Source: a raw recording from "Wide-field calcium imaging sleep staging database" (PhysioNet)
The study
A collection of widefield GCaMP recordings from 12 mice at 16.81 Hz, with each 10 s epoch scored by the authors as wake, NREM sleep, REM sleep or artefact. As its name says, the database is for sleep staging from such imaging.

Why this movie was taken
It is one recording of many, from mouse Ms1, and was not picked for a particular event; this minute was selected to hold a change of scored state if there was one. The authors scored 0 to 30 s as NREM sleep and 30 to 60 s as awake, in 10 s steps, so the switch is not timed more finely. No stimulus is mentioned. One grey panel shows the dorsal cortex, front apparently up; outside the brain is black. Grey reports GCaMP calcium signal: mid-grey is baseline, white +1.3%, black -1.3%, with one contrast throughout. Single cells are not resolved. The whole-brain mean appears to have been removed, so shared slow waves are hidden and regions can look opposed. The 504 frames cover 60 s (about 0.12 s each), each the mean of 2, enlarged 4-fold. Spatial scale and exact genotype are not given.

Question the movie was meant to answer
What spatial and temporal patterns does cortical calcium activity show in each scored state, and do they differ between states?

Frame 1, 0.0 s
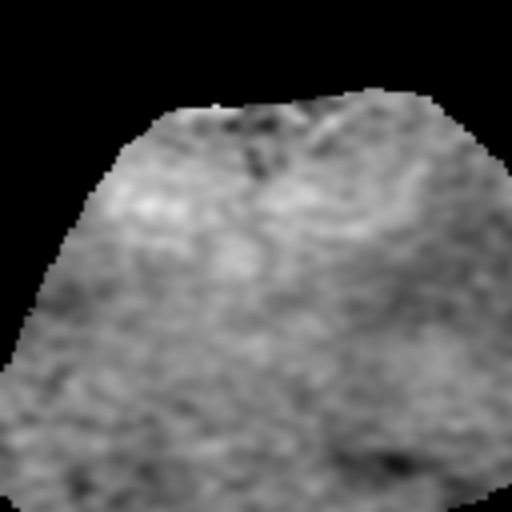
The system is the dorsal cortex of a living mouse, with both hemispheres seen from above: frontal and motor areas at the front, somatosensory cortex to the sides, retrosplenial and visual areas behind. When neurons fire, calcium enters through voltage-gated channels and GCaMP brightens, so each point pools the activity of many cell bodies and their processes, blurred by the sensor's slow kinetics. In NREM sleep, other work shows cortical neurons alternating between depolarised, firing up states and silent down states, often in waves that cross the cortex. On waking, cholinergic and noradrenergic input, among others, suppresses that alternation and lets areas work more independently. The recording asks whether these regimes leave different calcium patterns.

The animal is in scored NREM sleep. Frontal cortex, probably including motor areas, carries more calcium than the cortical average on both sides, strongest in one hemisphere, while lateral cortex of the other hemisphere and a small posterior patch sit below it. This could be one phase of a slow wave with frontal areas in an up state. Because the shared signal was removed, though, the low regions need not be silent, and a single frame cannot show travel. The fine mottling is probably noise, and the sharp anterior midline marks could be noise, slight motion or vessels.

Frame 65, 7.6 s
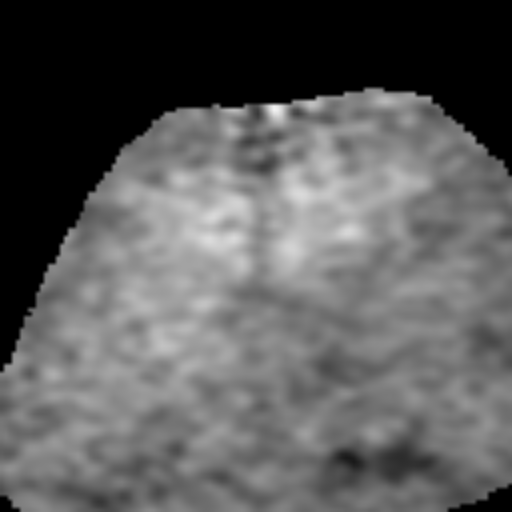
Frontal cortex, probably including motor areas, holds more calcium than the cortical average throughout this NREM stretch, and its lead rises and falls without being lost. The lead is strong at 0, 2.5, 5.1 and 7.6 s, weaker at 1.3 and 6.3 s, and strongest near 4.2 s, when a broad band on both sides jumps within about a quarter of a second to some 0.8% above posterior cortex. Frontal neurons are probably kept engaged for seconds, with extra recruitment on top. The stronger hemisphere changes: first one, then the other at 2.5 s, and now both medial frontal areas are high, split by a thin low line that is probably the midline sinus. Callosal fibres or shared thalamic input could link the two sides.

Between the 4.2 s peak and 5.1 s, low patches lie in posteromedial cortex, roughly mirrored across the midline and opposite to the frontal rise. This fits areas cycling out of phase, but removing the mean could also push them down.

The low posterior patch noted earlier stays put throughout, so it is more likely a vessel or blood-related signal than a wave phase.

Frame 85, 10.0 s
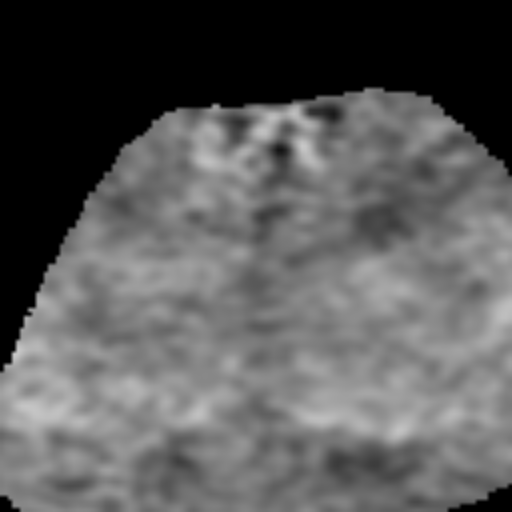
Relative calcium shifts from the front of the cortex to the back during scored NREM sleep, in overlapping steps that take seconds. Both frontal areas lead until about 9.3 s. Mid-lateral cortex, probably somatosensory, has been climbing for some seconds, from about 0.3% below average at 6 s in one hemisphere, and stands about 0.25% high on both sides at 8.6 to 8.8 s. It drops back by 9.3 s, and frontal calcium falls between 9.3 and 10.0 s. Posterior cortex rises only from about 9.7 s, and at 10.0 s a posterior band is high while one frontal area sits below average.

This order runs front to back, but the step from mid-lateral to posterior cortex takes over a second. Slow waves imaged with GCaMP in anaesthetised mice travel at about 26 to 30 mm/s (PMC7189682), which would cross the cortex in a fraction of a second. A single travelling up state is therefore unlikely; the areas more probably take turns in being recruited, and mean removal could sharpen the contrast.

The midline sinus darkens at 8.8 s, then partly recovers. Tissue with little GCaMP would do this if a large shared rise were subtracted, perhaps the hidden slow wave.

The posterior low patch deepens from about 0.3 to 0.5% below average over 6 to 8 s and eases only slightly by 10.0 s, with a fainter opposite partner. Change this slow suits blood volume, though visual cortex activity may contribute.

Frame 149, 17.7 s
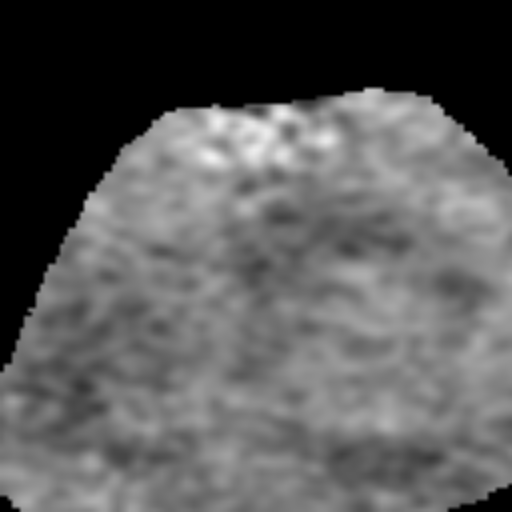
Posterior and mid-lateral cortex now dominate while frontal cortex stays mostly below average on both sides, reversing the earlier NREM balance. Posterior cortex surges on both sides near 10.4, 13.6 and 15.1 s, reaching about 0.5% above average in the last, and frontal cortex dips each time, to its broadest low at 15.1 s. Between surges the balance relaxes: the map is nearly even at 11.3 s, two roughly mirrored mid-lateral areas, probably somatosensory, are strongly high at 12.5 s, and the posterior lead weakens again near 14.3 s. The contrast fades by 16.3 s, and at 17.7 s frontal cortex of one hemisphere is slightly high again, with posterolateral cortex on that side low.

The mirror symmetry fits callosal or shared thalamic recruitment. Surges 1.5 to 3 s apart fall around or below the slow end of the delta range, and each lasts longer than one wave needs to cross the cortex (PMC7189682). They are probably bouts in which posterior neurons fire more than frontal ones, possibly each holding several hidden waves. The frontal low extends well beside the midline sinus, so vessels alone do not explain it; frontal neurons may be in down states, or merely less active than the subtracted mean. Frontal dominance is therefore intermittent in this NREM stretch.

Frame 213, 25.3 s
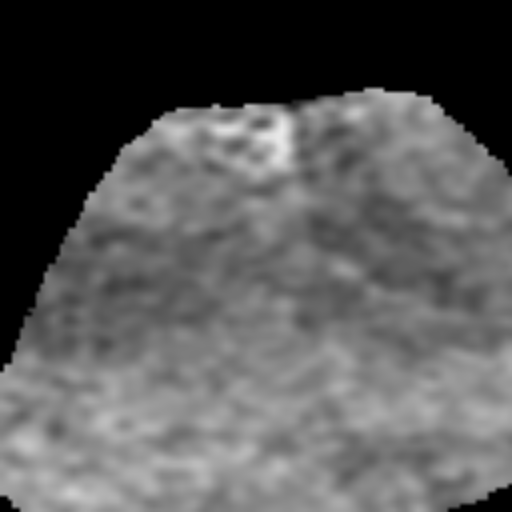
Posterior cortex, probably including visual and retrosplenial areas, holds the higher relative calcium for most of this NREM stretch, and frontal cortex takes over only briefly. After one frontal area leads slightly near 18.4 s, medial frontal cortex is low at 19.0 s and posterior cortex is modestly high through 21.5 s. By 22.8 s both frontal areas have risen and two posterior patches have dipped, but at 24.0 s the balance has swung back. At 25.3 s mid-lateral cortex, probably somatosensory, is low on both sides, the opposite of its 12.5 s peak. The same neurons are therefore probably being recruited and released repeatedly. Other widefield work found NREM cortex swinging transiently between an occipital pattern and an opposing anterolateral one (PMC9653484), which this exchange resembles; it takes 2 to 3 s each way here, slower than single up and down states.

The midline becomes darker than its flanks again during the 22.8 s frontal rise, as at 8.8 s, and a subtracted shared wave exposing the weakly labelled sinus could do this. It was also dark through the frontal lows before 17.7 s, so it does not follow the frontal lead.

The anterior midline marks change pattern in every sample, so noise or slight brain motion probably contributes.

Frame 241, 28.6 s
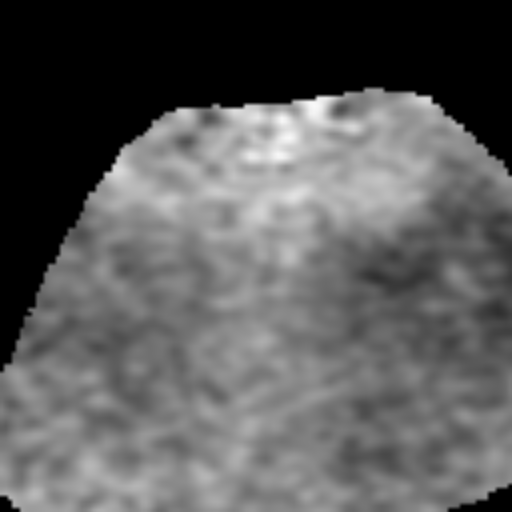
Relative calcium passes from the back of the cortex to the front over about 2 s, still in scored NREM sleep. Posterior cortex holds a broad high band until 26.4 s and loses it by 27.6 s. Frontal cortex, probably including motor areas, rises from 27.0 s, forms a strong patch in one hemisphere at 28.0 s, and is high on both sides at 28.6 s.

Mid-lateral cortex between them, probably somatosensory, stays low in every sample and ends lowest in the hemisphere with the strong frontal patch. Unlike the handover near 10 s, this one gives no sign of activity passing through the middle; front and back probably have separate inputs or long-range links. Three seconds is also long for a single down state, so these neurons are probably less active than the mean, or miss several waves.

The anterior midline stays bright throughout and peaks near 27.2 s, as a weakly labelled sinus would if the subtracted shared signal were low, though medial cortex may contribute.

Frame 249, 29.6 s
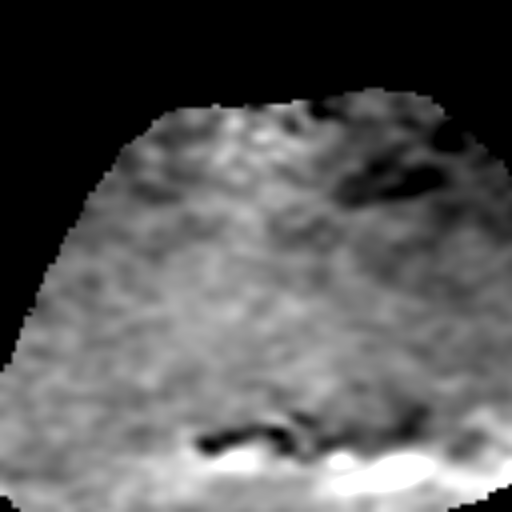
The mouse probably moves here, and may be waking, half a second before the scored switch at 30 s. Until 29.2 s the cortex only winds down its last NREM pattern: frontal areas lose some of their lead, mid-lateral cortex becomes less low, and the map evens out. Between 29.2 and 29.5 s, sharp paired bands appear at the back of the cortex, strongly high along the rear margin and low just in front, and both persist at 29.6 s. Frontal cortex of one hemisphere then drops steeply in elongated, hard-edged patches.

Neuronal calcium in this recording has formed broad, soft, often mirrored areas. These abrupt, narrow opposites look more like vessels or tissue edges displaced by brain movement, perhaps along the transverse sinus, so they should not be read as visual cortex firing or frontal silence. Arousal often brings body movement in mice, but a twitch in sleep could do the same, and no muscle or pupil signal is shown. Real activity changes may be hidden beneath.

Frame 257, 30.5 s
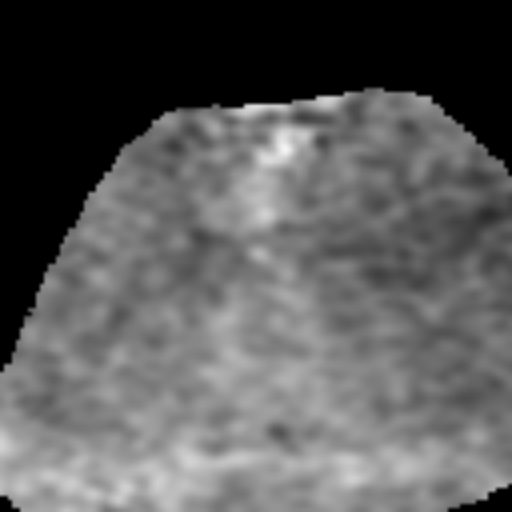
The brain appears to settle back after the brief movement, and the cortex enters scored wake without a strong front-to-back contrast. The hard-edged frontal low persists at 29.7 s, shrinks by 29.9 s and is almost gone at 30.1 s. The low band at the back fades more slowly, leaving a small spot by 30.5 s. Such rapid loss without a spreading front supports displaced tissue or vessels rather than frontal neurons going silent and recovering.

What remains is mild: lateral cortex in one hemisphere stays slightly low, while the rear margin stays high and the anterior midline brightens from about 30.1 s. If both strips overlie weakly labelled venous sinuses, they would look high when the subtracted cortex-wide calcium is low, perhaps as synchronous sleep firing stops. Medial frontal activity, residual displacement or blood changes could also contribute. Half a second without broad alternation is too short to establish a waking pattern, since NREM maps also flattened at times.

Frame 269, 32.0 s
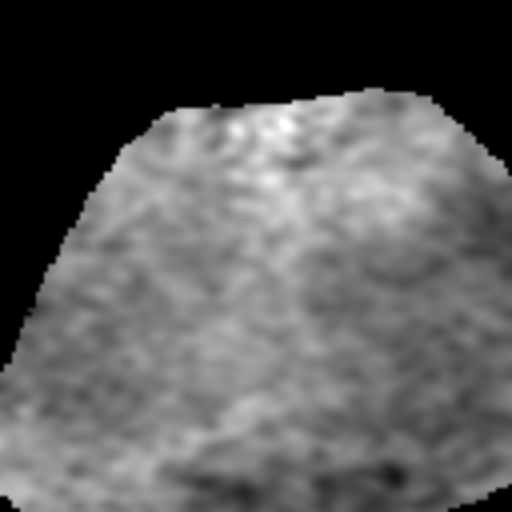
Frontal cortex, probably including motor areas, regains relative calcium over about a second of scored wake. It rises gradually from about 31.0 s in one hemisphere and is mildly high on both sides by 32.0 s, still stronger in that hemisphere. Mid-lateral cortex, probably somatosensory, is low on both sides at 31.3 s; afterwards the low eases but persists at the lateral edge of the stronger side. Motor recruitment on arousal could do this, but NREM also showed this front-high, lateral-low arrangement, so it does not mark waking.

The anterior midline is brightest from about 30.8 to 31.7 s and has lost half of that by 32.0 s, perhaps as the subtracted shared calcium recovers. The rear margin's centre darkens steadily over the same time, from about 0.3% above average at 30.5 s to 0.2% below at 32.0 s, so one explanation does not fit both strips. The rear darkening and the frontal rise run together, so brain tissue easing back after the movement, or a blood-volume change, could feed both. In head-fixed mice the large draining veins lose blood early in locomotion and refill later (PMC11931294), so a delayed venous rise is possible but not shown here.

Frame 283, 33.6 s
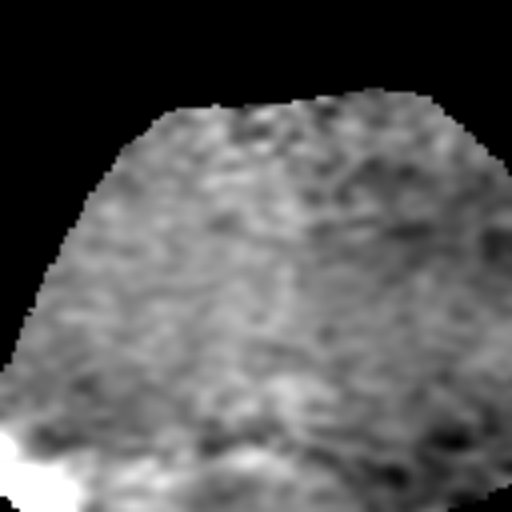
The mouse probably moves again about 3.5 s into scored wake, and two movements within 4 s fit arousal better than a single sleep twitch. Until 32.8 s, frontal cortex of one hemisphere, probably including motor areas, keeps its mild lead while lateral cortex beside it stays low. The contrast nearly evens out at 33.0 s and partly returns by 33.4 s.

From 33.4 s the posterolateral margin of the other hemisphere brightens, exceeding the display range by 33.6 s, as hard-edged lows appear in the formerly leading frontal area and dark spots at its own hemisphere's rear. These opposite edge changes suggest a sideways shift or tilt of the brain. Visual cortex is known to become more active in moving mice, but a one-sided rise hugging the margin is weak evidence for it.

The anterior midline is still moderately bright at 32.2 s and fades by 32.8 s. The rear centre is darkest near 32.4 s and recovers before the shift, compatible with slow blood changes or settling tissue.

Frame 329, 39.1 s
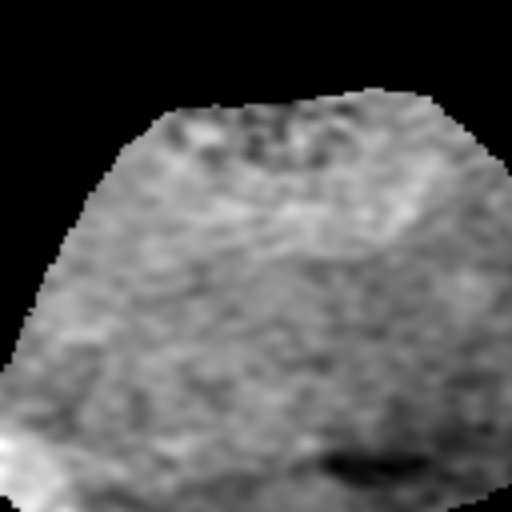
The awake brain probably shifts again at 35.0 s, the third such event since 29.5 s, and frontal calcium falls with it. Frontal areas, probably including motor cortex, are slightly high at 34.6 s. Within about a tenth of a second at 35.0 s both drop to 0.3 to 0.4% below average, while a narrow bright, wavy-edged band appears along the rear margin and the dark rear spot is briefly lost. So sudden a joint change favours displacement, as at 29.5 s. The frontal low is soft, though, and covers the same area as the frontal leads seen in NREM, so neurons there may also have quietened with the movement.

Posteromedial cortex, probably retrosplenial, then holds a weak lead through 37.3 s. Frontal calcium climbs back over about 3 s, returning from 38.2 s and forming a broad bilateral band by 39.1 s, as the rear spot darkens again in step. Motor recruitment is possible, but settling tissue or blood could share in a rise tied this closely to the rear.

The anterior midline brightens from 34.7 s, before the shift, is brightest near 36.5 to 36.9 s, and is mottled and partly dark by 39.1 s. It may mirror the subtracted shared signal through a weakly labelled sinus, with medial frontal neurons adding to it.

The opposite posterolateral high lasts throughout, so the 33.5 s movement probably left a lasting shift or a blood-volume change, more than a passing twitch.

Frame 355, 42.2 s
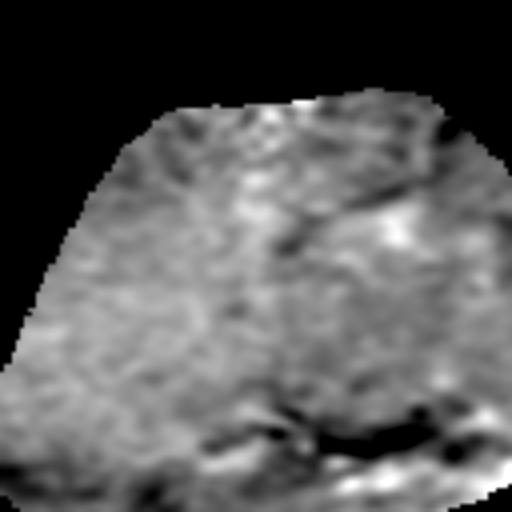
The mouse probably moves again near 42 s, its fourth apparent movement since arousal began. Between 42.0 and 42.2 s the long-lasting posterolateral high in one hemisphere flips to low, while the other hemisphere's rear low widens beside a newly bright margin. A thin dark line with a bright border also appears across that hemisphere's frontal cortex, as a displaced vessel would. This flip favours a lasting brain shift over blood volume for the posterolateral high, because blood usually changes over seconds. It also makes sustained visual cortex firing less likely.

Before this, awake frontal cortex, probably including motor areas, loses its lead by 40.2 s and regains it on both sides by 40.8 s, weakening slightly by 41.7 s. Frontal neurons may be recruited again before the movement, but earlier rises came without one. This half-second return comes with no hard-edged change, so it is better evidence for neuronal recruitment than the drop at 35.0 s, and it shows that awake frontal cortex can change as fast as NREM cortex did.

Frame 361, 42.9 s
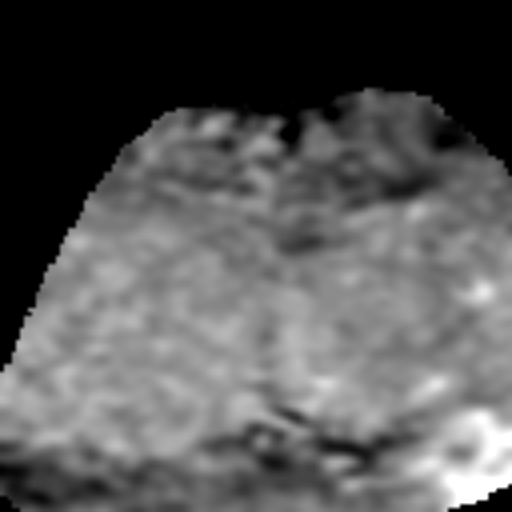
The awake brain probably stays displaced for about half a second and then shifts again rather than returning to rest. The dark line and its bright border across one hemisphere's frontal cortex sharpen from 42.3 s, hold almost in place to 42.7 s, then fade by 42.9 s. Over the last two samples, that hemisphere's rear low breaks up as its posterolateral margin brightens beyond the display range. The opposite hemisphere's rear stays low. Paired changes at vessel-like borders and margins fit tissue moving or tilting better than calcium spreading between areas.

Mid-lateral cortex of the opposite hemisphere, probably somatosensory, rises to about 0.6% above average at 42.3 s and is still clearly high at 42.8 s, while its partner barely changes. The area is broad and soft-edged, and subtracting a mean lowered by the dark edges explains only about 0.1 to 0.15% of it. Facial movement raises somatosensory and motor calcium in awake mice (PMC9653484), so movement-driven input is probable, though a tilt could brighten one side.

Frontal cortex, probably including motor areas, loses the lead it had before the movement and ends below average on both sides, behind a fairly sharp boundary. Its neurons may have quietened, but tilt could produce this too. The anterior midline brightens from 42.3 s and fades by 42.9 s with the frontal border, so here displacement explains it better than the hidden shared signal.

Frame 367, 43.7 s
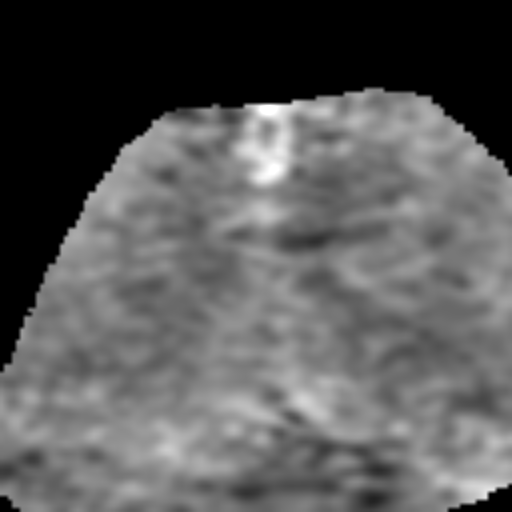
The awake brain probably settles back over about half a second, as after the first movement. The hard-edged frontal low breaks up between 42.9 and 43.2 s without a front spreading inward, leaving only a mild low in one hemisphere by 43.3 s. This favours tilt over frontal neurons going quiet. The posterolateral high and the opposite rear low fade more slowly and are weak by 43.7 s. The one-sided mid-lateral rise, probably somatosensory, is still about 0.3% at 43.2 s and nearly gone by 43.4 s. Neurons released from movement-driven input would do this, but its loss alongside the edges leaves tilt possible.

A short dark line beside the midline in frontal cortex stays in place and is clear again at 43.7 s, so it is probably a vessel not yet fully realigned.

The anterior midline, still patchily dark at 43.1 s, brightens from 43.2 s and exceeds the display range by 43.7 s. It also brightened after the first movement. A falling shared calcium signal could expose the weakly labelled sinus this way, but residual displacement or blood changes remain possible.

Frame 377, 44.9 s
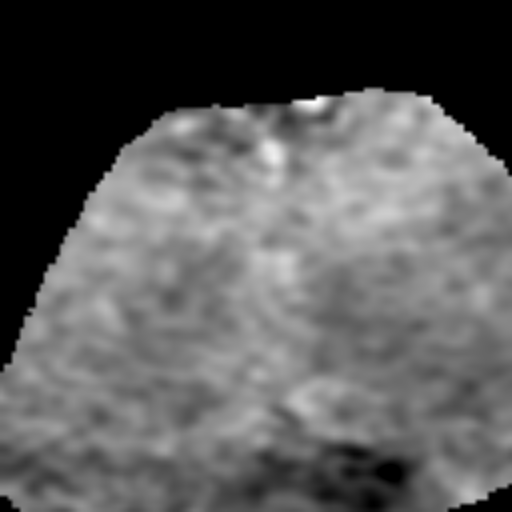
After the movement, awake cortex gradually restores its mild frontal lead. Frontal areas, probably including motor cortex, brighten patchily from about 44.0 s and form a broad bilateral rise by 44.9 s, as after the first movement. The dark frontal line fades by 44.0 s, supporting a vessel slipping back into register.

The anterior midline stays intense to about 44.3 s, when a thin bright tail runs back between the hemispheres, then shrinks to a small spot by 44.9 s. That shape follows the sagittal sinus and fits weakly labelled tissue mirroring a subtracted shared signal that dips and recovers, though residual displacement remains possible.

Meanwhile the rear centre darkens steadily, most in one hemisphere. Frontal rise and rear darkening have now returned together after three movements, near 31 to 32, 35 to 39 and 44 to 45 s. Frontal neurons are probably recruited again, since the lead has the shape it had in still NREM, but tissue settling or blood refilling near the rear sinuses could feed both changes. Refilling would have to be delayed, because the large draining veins of other mice first lose blood as locomotion starts (PMC11931294).

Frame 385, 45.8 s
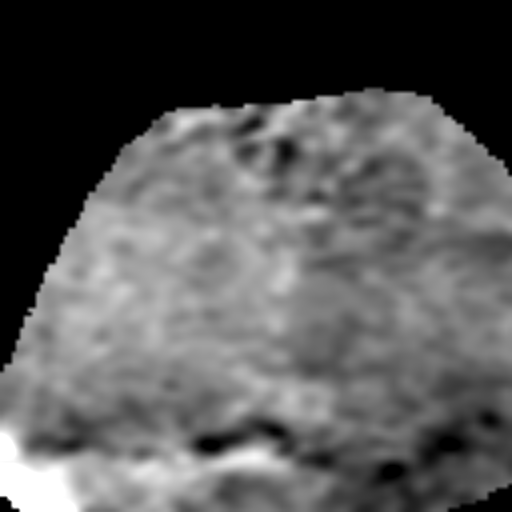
The mouse probably moves a fifth time near 45.4 s, just after awake frontal activity peaks. Frontal cortex, probably including motor areas, strengthens through 45.3 s on both sides, spreading into lateral cortex of one hemisphere, and its lead is gone by 45.7 s. Motor preparation could explain this rise, since frontal calcium also led before the 42 s movement, but it did not clearly lead before the shift at 35.0 s, and similar rises came without movement.

The posterior low widens across both hemispheres by 45.3 s. Within about 0.1 s a bright wavy band cuts through it, sharpening into paired bright and dark edges by 45.7 s as one posterolateral margin exceeds the display range. The opposite hemisphere's frontal cortex then develops a rounded, fairly sharp-edged low. This repeats the layout seen at 33.6 s, so the brain probably shifts along a similar path, and the low need not mean frontal silence.

Mid-lateral cortex of the hemisphere with the bright margin, probably somatosensory, climbs to about 0.4% by 45.8 s. It also rose near 42.3 s, when the rear edges moved the opposite way. A rise that ignores the direction of the shift suggests neurons driven by the movement more than tilt.

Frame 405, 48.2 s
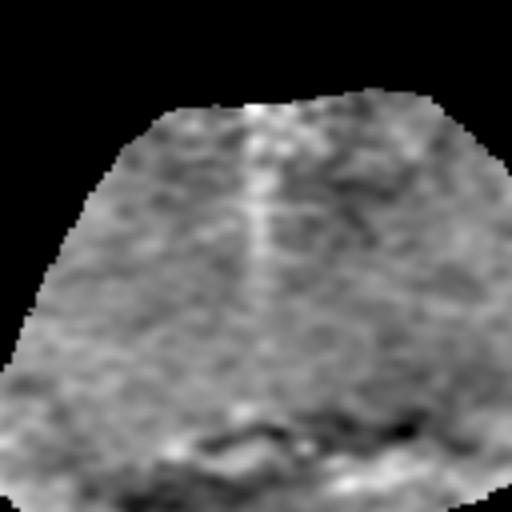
The awake brain probably stays displaced for about two seconds, then shifts again near 48 s. The posterolateral high in one hemisphere and the opposite rear low hold their places through 47.4 s and weaken by 47.8 s. By 48.2 s the high is gone, and the opposite rear margin has turned bright behind a narrow dark edge, while the wavy paired edges return near the midline. This abrupt reversal resembles the one near 42 s, so a further movement or a recoil is likelier than visual cortex switching activity.

Mid-lateral cortex of the displaced hemisphere, probably somatosensory, stays 0.4 to 0.5% high until 46.2 s and is back to average by 46.6 s, while the posterolateral edge stays displaced. Because the soft rise ends without the edge, it is probably a burst of neuronal activity tied to the movement rather than part of the tilt. Frontal cortex, probably including motor areas, does not regain its bilateral lead; one side stays patchily low, from tilt or reduced firing.

The anterior midline brightens from about 47.0 s, while the rear is still displaced, and remains a narrow strip reaching mid-cortex. This timing weakens settling as its cause and suits a sagittal sinus exposed by a falling shared signal, though whether calcium or blood lowers that signal is unclear.

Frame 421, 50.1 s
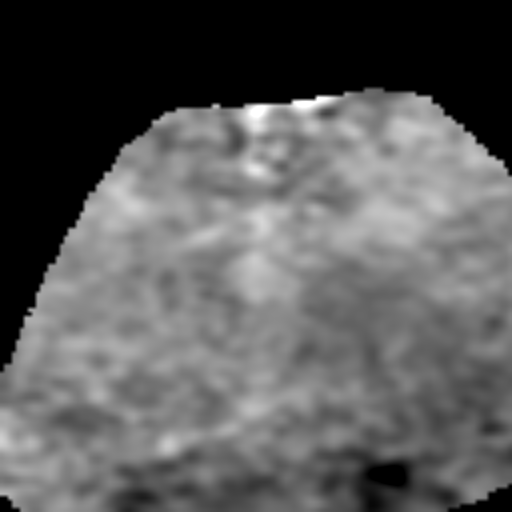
The awake brain probably settles over about a second, and frontal cortex then recovers its mild lead. The paired edges at the back are mostly gone by 48.5 s and the bright posterolateral margin by 49.1 s. A curved, fairly sharp low across frontal cortex, strongest in the same hemisphere, outlasts them and fades by 49.5 s, again favouring tilt over frontal silence.

By 50.1 s frontal and frontolateral areas, probably including motor cortex, are softly high on both sides, while mid-lateral to posterior cortex of one hemisphere is broadly low. These soft areas suggest neuronal recruitment at the front and relative quiet behind, as seen in NREM too, though mean removal or blood could contribute.

The compact rear spot in that hemisphere, briefly bright at the 48.3 s peak of the shift, falls steadily from then on, passing the average near 48.7 s and reaching about 0.7% below it by 50.1 s. The fall begins as soon as the displacement eases, so returning tissue explains it at least as well as a delayed filling of the rear sinus. The midline strip fades by 49.1 s, but a wider, soft mid-cortical patch appears by 50.1 s, so medial neurons may contribute alongside the sinus.

